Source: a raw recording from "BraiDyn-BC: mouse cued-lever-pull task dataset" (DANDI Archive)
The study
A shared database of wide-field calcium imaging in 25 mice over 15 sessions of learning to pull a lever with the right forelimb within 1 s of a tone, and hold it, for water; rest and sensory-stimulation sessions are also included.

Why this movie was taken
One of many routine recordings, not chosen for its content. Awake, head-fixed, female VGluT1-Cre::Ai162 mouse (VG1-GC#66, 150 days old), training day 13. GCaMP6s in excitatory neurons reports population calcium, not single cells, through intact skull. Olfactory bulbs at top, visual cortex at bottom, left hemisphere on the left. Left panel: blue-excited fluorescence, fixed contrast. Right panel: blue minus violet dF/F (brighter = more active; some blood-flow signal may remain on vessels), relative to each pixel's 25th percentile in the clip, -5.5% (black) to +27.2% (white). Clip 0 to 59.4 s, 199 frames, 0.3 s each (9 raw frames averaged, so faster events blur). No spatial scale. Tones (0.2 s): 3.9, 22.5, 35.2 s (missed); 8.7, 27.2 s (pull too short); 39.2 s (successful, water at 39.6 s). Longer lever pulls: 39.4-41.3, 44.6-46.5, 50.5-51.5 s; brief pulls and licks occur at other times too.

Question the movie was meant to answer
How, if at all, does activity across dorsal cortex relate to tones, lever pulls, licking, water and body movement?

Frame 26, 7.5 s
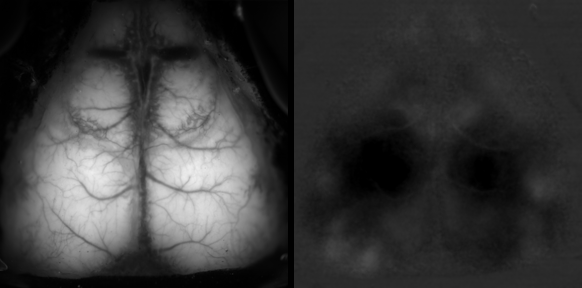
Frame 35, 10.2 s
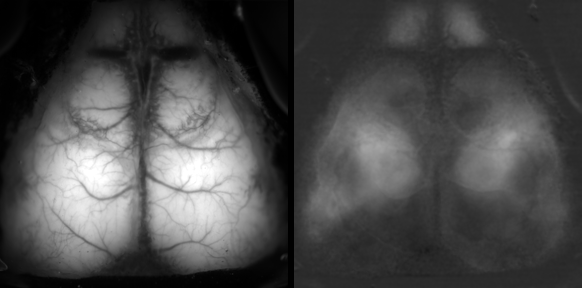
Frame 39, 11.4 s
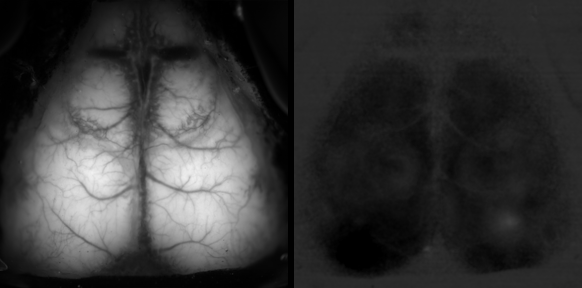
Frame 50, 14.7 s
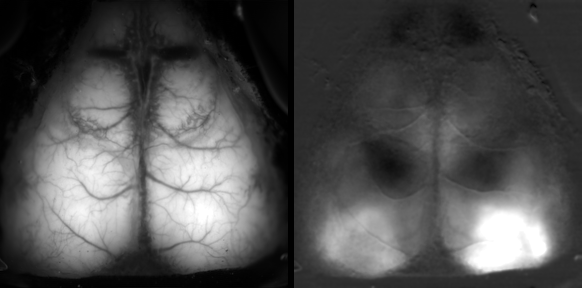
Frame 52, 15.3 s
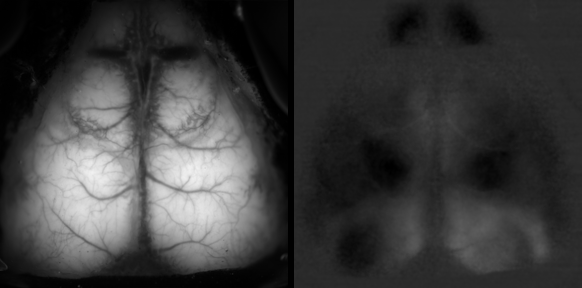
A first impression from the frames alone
Abrupt bilateral visual-cortex surges in a still, uncued mouse, rising and ending within about 0.6 s. Seen: at 6.6 s both visual cortices reach about 20%. At 14.7 s the right exceeds the display limit. Limb cortex stays deeply suppressed, and no tone, pull or lick coincides. At 7.5 and 15.3 s the signal is largely gone or below reference in places. These are among the largest events in the clip, yet they run opposite to the movement-linked pattern that dominates it. Established: GCaMP6s normally decays more slowly than spiking, so such a steep fall needs a near-complete stop in firing or a small subtractive component. Inference: candidates are a blink or saccade, a transient light input, or a spontaneous synchronous event in quiet wakefulness. None is settled by the background.

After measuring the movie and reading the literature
Brief two-sided visual-cortex flashes without a cue
In a mouse recorded in the dark, the visual areas on both sides of the brain twice lit up for about half a second with no cue, lever pull or lick at that moment; clips from two other mice each show one similar flash and a third a mixed one, and what triggers them is untested.

What triggers these surges could not be tested: eye video, 30 Hz frames and whole sessions were not available.

The two surges are real. At 6.6 and 14.7 s visual cortex on both sides rises by 20-25% and falls back with a half-width of about 0.6 s, while the other visual peaks above 16% in the clip last 1.3-3 s. The right side clips the display at 14.7 s; the unclipped panel gives 31% locally. The first falls in the stillest 2 s of the clip. The second does not: a pull and licks follow 0.8 s later. Limb cortex rises by under 3 points at each peak, and after the first surge frontal motor cortex briefly equals visual cortex at about 8%, so the events are visual-led rather than purely visual.

Artefacts do not explain them. Blue fluorescence alone shows them and violet is nearly flat to the peak. The 0.2 px image shift alters regional means by at most 0.4%. A motionless image carrying only the brightness pattern, registered by intensity, yields a similar shift with the expected sign; since the authors align on blue frames, brightness probably moved the picture. Averaging nine frames can only blur and lower a surge, and may hide a shorter event or a 5 Hz rhythm. The 25th-percentile reference makes the below-zero values, not the peaks. One minute per session cannot give a reliable rate.

Clean repeats occur in 2 of 5 other movies, both from other mice. A third, from a rest session, turns cortex-wide in the next bin. The same mouse on day 9 and another mouse show none. Midline retrosplenial and medial frontal cortex lag V1 by one bin in 2 of 4 events and peak with it in the other 2. A link to stillness (p = 0.0008, five events) weakens to 0.06 at a looser threshold and is partly built in by requiring quiet limb cortex.

The box was dark, which disfavours blinks and light. Saccades drive V1 without retinal input, but are commoner than these events and engage few excitatory cells. Aberrant GCaMP events are usually antero-lateral and more frequent, and the source reports none, but I could not test width. The nearest known result is spontaneous V1 bouts of about half a second in voltage imaging.

My reading (inference): genuine visual-cortex discharges, more likely spontaneous than saccade-linked, a new example of a known kind. The steep fall is in blue itself, so subtraction does not make it; it is the steepest, in SD units, of the six movies, so the first reader's abrupt stop in firing remains plausible.

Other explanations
1. Saccade or other eye movement, about 0.25. For: V1 responds to saccades even with retinas silenced by TTX. Against: head-fixed mice make 3.1 +/- 0.9 saccades/min, yet 5 events occur in 6 one-minute clips, so most saccades would have to fail; and few excitatory neurons are saccade-responsive in a large survey (2.3% in Slc17a7;Ai94, higher in TIGRE 2.0 lines). Eye video not available: untested.
2. Interictal-like event of a GCaMP line, about 0.15. For: brief, large, bilateral, outlying in prominence against width; Slc17a7-Cre;Camk2a-tTA;Ai93 showed such events in 1 of 5 mice. Against: published events are mostly antero-lateral and more frequent (above 0.1 Hz); here 1-2 per minute. The source says its mice showed none (Fig. S2, not seen). A proper width test needs 30 Hz frames: untested.
3. Blink or light, about 0.05. Against: dark box, no global change. Lamp and eyelid records not seen.
4. Motion or blood flow, below 0.03. Against: a 0.22 px shift changes ROI means by at most 0.4%, and violet is nearly flat to the peak. The shift is consistent with registration bias: a motionless image carrying only the brightness pattern gives -0.17, -0.17, +0.15, +0.11 and -0.07 px for f23, 50, 56, 61 and 182, against measured +0.20, +0.22, -0.18, -0.12 and +0.12 (opposite sign expected). The authors register on blue frames. I used correlation registration, not their NoRMCorre code, so this is consistent, not proven.
5. Arousal or coming movement. For: event 2 precedes a pull and licks by 0.8 s. Against: event 1 lies in the stillest bin, with no pull or lick until 8.9 s.

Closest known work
Nearest: PMC12894671 (opened, passages), cortex-wide voltage imaging in awake mice: spontaneous 5-Hz bouts in V1 (median 480 ms after drug injection), with retrosplenial partners shown for evoked bouts. Same: spontaneous V1 activity of about 0.5 s, with a retrosplenial partner. Differs: voltage, oscillation resolved, visual stimuli, partly after a psychedelic. Left as new: only the calcium-imaging appearance in a dark box, bilateral, in 2 clean other mice.
PMC9534749 (opened, passages): saccade responses in V1 without retinal input; single units with eye tracking.
PMC10506534 (opened, passages): two-photon survey; a minority of cells respond to saccades.
PMC5604087 (opened, passages): brief, large, bilateral events in GCaMP lines; mostly antero-lateral, more frequent.
PMC5883328 (opened, passages): arousal and locomotion effects on V1 voltage; slower, movement-linked.
PMC12307678 (opened, passages): the source.

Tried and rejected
Image motion as cause: rejected.
Violet subtraction or vessel signal: rejected as cause.
Global light: rejected, olfactory bulb below reference at both peaks.
Bright spot at upper right as movement marker: its intensity does not follow the surges.
V1 core peaking before its rim: not supported, same bin in 4 of 4 events.
Retrosplenial and frontal cortex always following V1: not supported, 2 of 4.
54.0-54.9 s as a third surge: slower (2.5 s) and weaker, not counted.
other3 19.2 s: widespread, not visual.
other5 6.9 and 20.1 s: whole cortex involved; fail at 10%, pass at 9%.
Same-mouse repeat: not found; its largest visual peak (27.9 s, 23.5%) is broader (1.3 s) with limb cortex at 12.5%.

